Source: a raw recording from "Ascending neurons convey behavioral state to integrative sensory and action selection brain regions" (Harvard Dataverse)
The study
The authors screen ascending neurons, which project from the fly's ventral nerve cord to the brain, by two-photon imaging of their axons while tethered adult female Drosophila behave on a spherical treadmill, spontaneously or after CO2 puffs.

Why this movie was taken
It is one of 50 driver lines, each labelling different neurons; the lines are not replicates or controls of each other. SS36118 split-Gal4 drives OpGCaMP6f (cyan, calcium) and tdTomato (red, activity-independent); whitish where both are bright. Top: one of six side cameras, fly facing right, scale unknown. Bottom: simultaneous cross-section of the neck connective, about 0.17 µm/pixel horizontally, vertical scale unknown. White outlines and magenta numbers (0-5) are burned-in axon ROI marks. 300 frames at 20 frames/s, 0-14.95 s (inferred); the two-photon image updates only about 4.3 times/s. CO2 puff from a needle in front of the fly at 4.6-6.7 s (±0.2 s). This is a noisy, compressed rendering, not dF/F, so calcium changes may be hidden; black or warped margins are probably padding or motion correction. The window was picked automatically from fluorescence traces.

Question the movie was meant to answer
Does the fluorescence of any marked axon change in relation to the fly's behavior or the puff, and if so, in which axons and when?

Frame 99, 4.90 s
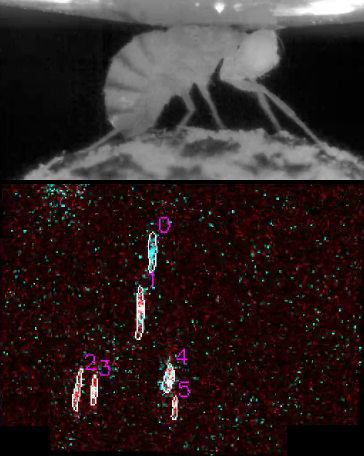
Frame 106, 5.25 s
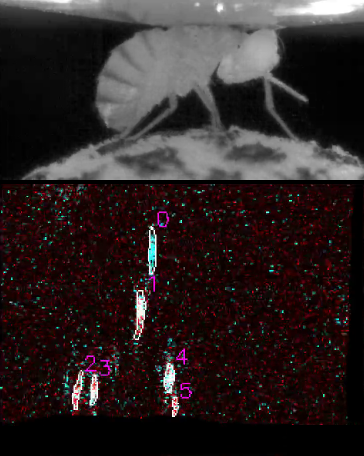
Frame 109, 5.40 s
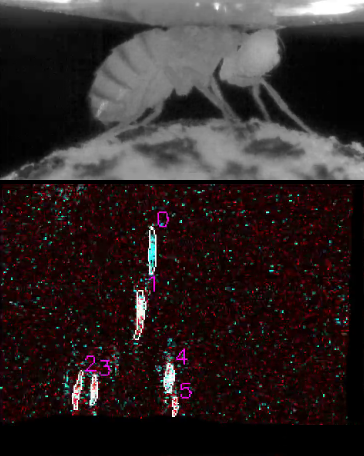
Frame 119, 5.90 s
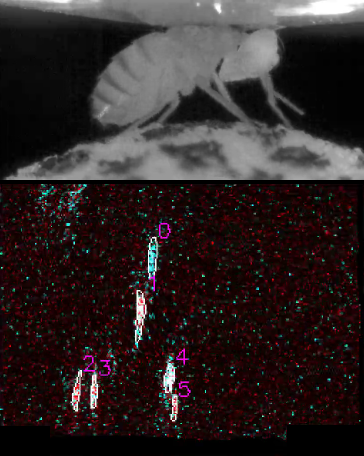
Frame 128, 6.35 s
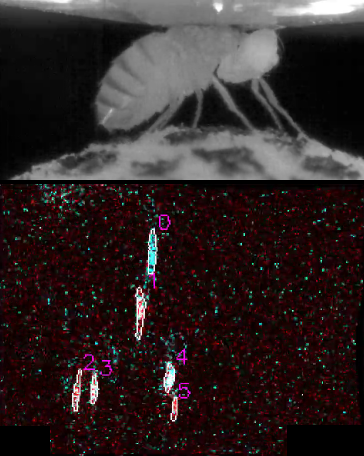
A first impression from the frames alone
Axons 3 and 4 hold raised calcium through the whole CO2/retreat episode, bridging the halts between backward strokes. Frames: axon 4 is OpGCaMP6f-rich from the image shown at 4.80 s and axon 3 over the next updates. Both stay high while the feet are planted and the ball nearly still (about 5.50-5.80 and 6.00-6.20 s), and fall over about a second after the gas and strokes end. Forward steps and turns do not bring this level back. Inference: the axons may carry a lasting aversive or retreat state, or the gas or touch itself, rather than leg timing. Slow indicator decay may fill part of the gaps, and gas and retreat overlap throughout.

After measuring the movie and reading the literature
Two neck axons brighten while gas is blown
In one fly and one gas puff, two nerve fibres on opposite sides of the neck brightened as the puff began, stayed bright until it stopped and then faded within about a second, whereas ten backward pushes made without gas did not bring them to that level.

The decisive tests are missing: this is one puff in one fly, with no repeat, no air control and no equally large retreat without gas. What follows is timing in a single excerpt; the cause is untested.

Ascending neurons carry news from the fly's nerve cord to the brain. Here two of four measurable axons, on opposite sides of the neck, brighten together when CO2 is blown at the fly. The event is real. From 4.80 to 6.90 s, 10 of 10 image updates in both axons exceed every value before and well after the episode. Axons 1 and 2 are nearly flat. The activity-independent red dye falls while green rises, so tissue shift does not produce it.

Some measurements are weaker. Up to half the pixels of axon 3 and 72% of axon 4 are near saturation, so the plateau's shape is not measured. Outside the outlines, green alone passes the outside maximum in only 4 and 2 of 10 updates, and the green/red ratio in 8 and 7. Each axon has one isolated high update without gas, at 9.90 and 13.65 s. The supposed halts still contain about ten times resting leg motion, though a third of that in strokes.

The reader proposed a lasting retreat state, or the gas or touch itself. The second fits better. Ten gas-free backward strokes do not bring either axon to the plateau, although they were smaller than the gas strokes (5-22 against 31-79 px). Using the paper's indicator half-lives and moving the puff edges by 0.2 s, the puff beats backward motion in 144 of 144 settings for each trace; an episode-long retreat state also fits worse. Against this, shifting the puff in time gives ranks of only 2-8 out of 60 for its unique contribution, and with decays of 2-3 s backward motion fits axon 3 better. A state that begins and ends with the gas cannot be told from a puff response.

Cropping, compression and an automatically chosen window limit generality: the window was selected from fluorescence traces, so it favours a striking event. They do not explain green rising while red falls.

The nearest known result, in the source paper, is the SS36112 pair, which responds to gust-like puffs of CO2 or air and not to backward walking. I found no mention of SS36118 in the text, but captions indicate its traces are plotted with the puff and regressed on it. I read this as another probable puff-responsive pair, ordinary given the paper.

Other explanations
1. Backward-stroke activity bridged by slow indicator decay (about 12%). For: tau 2-3 s fits axon 3 better than the puff, and 1.5 s nearly equal; gas strokes were the largest. Against: 0 of 144 settings per trace favour it within the paper's 0.2-0.95 s half-life; 10 gas-free strokes fail to reach the plateau; signal visible by 4.80 s, before the 4.90 s stroke, though puff time is ±0.2 s.

2. Lasting aversive or retreat state (about 10%). For: activity persists when strokes pause. Against: a box over the whole retreat (4.85-8.1 s, my choice) reaches R2 0.34 and 0.50, against 0.74 and 0.68 for the puff; the signal falls while strokes continue. A state that starts and stops with the gas cannot be separated from a puff response here.

3. Tissue shift, focus, ROI or display artefact (about 2%). Against: red falls while green rises; axons 1 and 2 flat. Clipping shapes the plateau but cannot create the rise.

4. General movement, posture or arousal (about 1%). Against: forward walking at 2.3-4.1 s leaves both low; leg-motion models reach R2 about 0.3; the curled abdomen at 14-15 s has no rise.

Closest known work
PMC10076225 (opened; source, nearest): the SS36112 pair of puff-responsive ANs. Same: ascending axons rise with puffs from a needle in front of the fly, and puff is separated from backward walking. Differs: another line, studied over many puffs and with air. Left as possibly new: only that two axons in SS36118 behave similarly during one puff; whether they are the same cells, or already scored in Fig. 2d, is unknown.

PMC6197219 (opened): moonwalker ascending neurons imaged in the neck. Same: strongly correlated left and right. Differs: activity goes with pushing on the ball; descending MDNs go with backward walking.

PMC9411199 (opened): neck-connective imaging, pan-neuronal; the passages found describe no puff response.

PMC7605633 (not opened; abstract): larval neurons for backward locomotion evoked by aversive input.

PMC7710706 (not opened; abstract): MDN targets for backward walking.

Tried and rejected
- Axons 0 and 5: outlines lost too often.
- Ring-only green as a clipping-free measure: weak on its own, exceeding outside values in only 4 and 2 of 10 updates; ratio better.
- TV-L1 flow on the ball: underestimates speed; phase correlation used, which may misjudge the largest jumps.
- Forward, leg-energy and retreat-episode models: worse than puff.
- Other movies as replicates: different neurons.
- Searches for SS36118 and for lasting puff-evoked ascending activity: no direct match.

